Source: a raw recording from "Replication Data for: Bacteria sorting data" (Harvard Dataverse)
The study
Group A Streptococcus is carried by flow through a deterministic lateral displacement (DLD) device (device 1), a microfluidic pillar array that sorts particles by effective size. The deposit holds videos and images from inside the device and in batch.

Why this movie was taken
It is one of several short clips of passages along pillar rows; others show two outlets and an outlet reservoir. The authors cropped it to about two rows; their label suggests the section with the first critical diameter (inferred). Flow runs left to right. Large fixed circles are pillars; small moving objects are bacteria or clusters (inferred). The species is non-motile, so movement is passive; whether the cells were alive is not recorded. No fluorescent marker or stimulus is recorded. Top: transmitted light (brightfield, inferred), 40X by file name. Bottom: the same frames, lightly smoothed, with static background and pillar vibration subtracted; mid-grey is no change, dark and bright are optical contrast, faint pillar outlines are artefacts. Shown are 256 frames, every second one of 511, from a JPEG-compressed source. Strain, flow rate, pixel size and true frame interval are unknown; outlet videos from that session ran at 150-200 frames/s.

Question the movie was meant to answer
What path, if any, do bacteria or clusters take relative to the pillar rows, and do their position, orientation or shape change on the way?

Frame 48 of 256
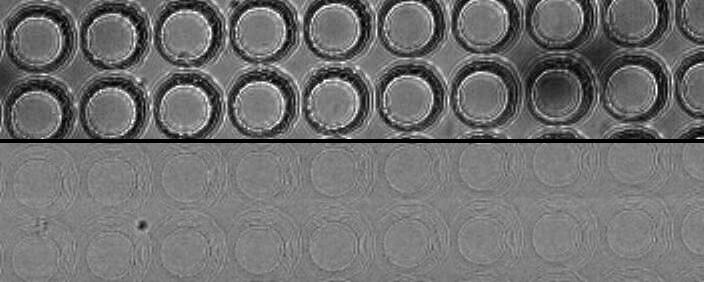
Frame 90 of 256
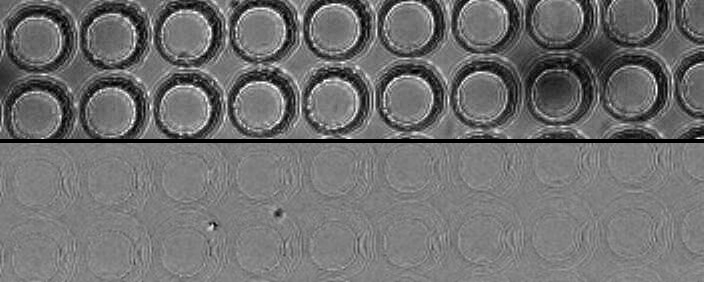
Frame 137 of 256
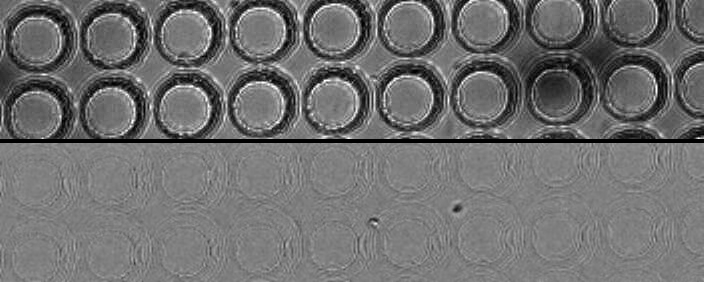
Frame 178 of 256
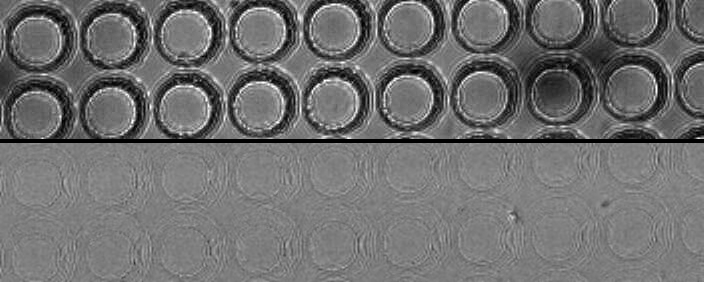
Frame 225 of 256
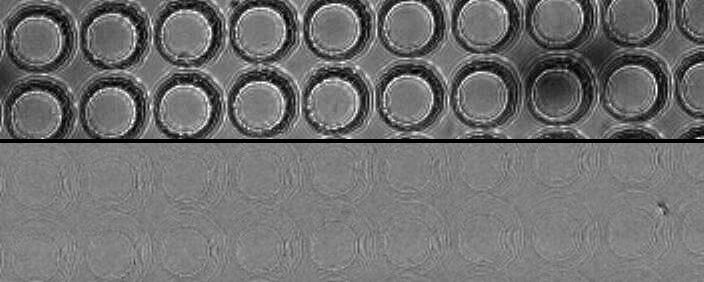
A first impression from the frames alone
Row tracking without visible pillar contact: the clear bodies cross near mid-gap, not against the pillar. Seen: both clear bodies cross each constriction about half a pillar spacing above the lower row's centre line, near mid-gap, and climb with the row. The best-tracked faint body does much the same. Established: in classical bump mode a pillar pushes the particle off its streamline when the particle lies within about one effective radius of the surface. Inference: a compact body near mid-gap should hardly be bumped, yet it should still lose roughly a third of a gap of flow to a 1-in-24 tilt over nine pillars, and no such loss is seen. Either the local flow follows the rows (camera rotation, wall or outlet effects), or the bodies are effectively much larger than they look (a chain along the optical axis, invisible capsule or polymer), or another force holds them off the pillars. The first option is the simplest and would mean this clip cannot show bump mode at all. The background does not settle it.

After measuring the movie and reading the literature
Bacteria ride pillar rows, probably by ordinary bumping
The bacteria look as if they pass midway between two pillars, but their wavy paths, and faint neighbours sinking past the rows in a sister clip, suggest they ride close to the lower pillar, as this kind of sorter is designed to make them do.

Deterministic lateral displacement works because fluid gradually crosses tilted pillar rows, while a particle too large for the layer beside a pillar is pushed back at each step. The first reader saw two streptococcal bodies climb with the rows yet apparently pass mid-gap, and favoured a flow that itself follows the rows.

What could not be tested comes first. The main clip offers no usable flow tracer: a template search that finds descending bodies in a sister clip (scores 4.29 and 3.8, null 0.58) finds nothing clear here (0.77, null 0.60). The true pillar wall is not imaged.

The observation holds for 2 of 2 clear bodies. They cross at 36.2 and 36.8 px above the lower row, about half the 74.3 px pitch, with no loss: A +0.08 +- 0.05 and B +0.51 +- 0.30 px per pillar. Injected losses were recovered. Three of three other clips show bodies at similar heights, though D and C sink somewhat between pillars (-0.42 +- 0.13, -0.50 +- 0.25).

The favoured inference is not supported. Mid-gap is judged from a bright ring, but the dark band around it is asymmetric by about 5 px, and the paths run along or over its edge. Path shape needs no wall: a mid-gap streamline should sag about 0.5 px, whereas 5 of 5 bright bodies sag 3.4-13.6 px, placing them at roughly 5-34% of the lane flux from the lower pillar. In the sister clip, two clean faint bodies starting high in a lane sink 1.65 +- 0.15 and 1.73 +- 0.10 px per pillar while a low one stays level. The model predicts 1.0-1.45. Flow there crosses the rows. Columns vertical to 0.6 degrees argue against simple camera rotation.

The fit is imperfect. Four of five bodies lie within about 1.5 px of contact for pillars 0.8 pitch wide; C does not. B sags more than any modelled streamline, and the model needs offsets of 2-5 px where the image suggests about 2.5. A third descending track is noisy, one low body rises, and one search hit rises.

Seen: heights, sags and descending neighbours. Inferred: flux position. Untested in this clip: contact as cause. The record already labels these clips 'displaced', and the mechanism is established (PMC6110767). I put ordinary bump mode at about 85%; only the heights of these few bodies are new.

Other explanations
Local flow follows the rows (the reader's favourite): about 8%. For: no tracer in the main clip. Against: columns vertical to about 0.6 degrees in 4 of 4 clips; two clean descending bodies in array_193501; 5 of 5 bright bodies on the low-flux side, though 'displaced' selection weakens that last point. Whether array_193501 shows the same pillars is ambiguous.

Body much larger than it looks (chain along the optical axis, invisible layer): about 4% as a necessary cause. For: C's model stand-off of 5.6 px against a 2.9 px radius, but C is imaged at another focus and is not yet steady. Against: not needed for A, B, D, E.

Repulsion: about 3%. Charge effects are described at low ionic strength (PMC7702211); buffer here is unrecorded.

Tracking or subtraction artefact: under 1% (injections).

Selection: clips are labelled 'displaced', so frequency of row-holding means nothing.

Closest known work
Nearest opened: PMC6110767 (passages read). Particles larger than twice the flow-lane width are pushed out of the lane beside an obstacle and displaced along the obstacle column. Same mechanism; sieve-type device, no bacteria.

PMC11506467 (passages read): defines bump and zigzag modes and first-lane-width critical size; different cells.

PMC7702211 (passages read): effective size, steric interactions dominant, charge effects at low ionic strength; electrically driven beads and liposomes.

PMC13118485 (passages read): cites DLD sorting of bacterial clusters (Akbari et al. 2026, not opened) and says rhombic arrays suit sequential Dc sections, as here.

Left as new: only the measured in-gap heights of these few streptococcal bodies, not a new mechanism.

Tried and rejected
Bright inner ring as the wall: rejected, dark band asymmetric. Trajectory phase as pillar-offset measure: inconclusive; height-peak shifts -4.4 to +1.8 px, fast-phase shifts +0.6 to +5.4 px. First injection test faulty, replaced by a check. Field matching between clips: 0.71 against 0.65 at a one-row offset for the two 194607 clips, 0.66 against 0.65 for 193501, so ambiguous. High-gain view saturated. Search for high-riding tracers: nothing clear above null in main (0.77 against 0.60), other3 (0.75 against 0.53) or other4 (0.54 against 0.52); array_193501 positive. Faint upper-side bodies in other3's lower lane (51.2, then 53.0 to 49.0 px) were too short to fit.

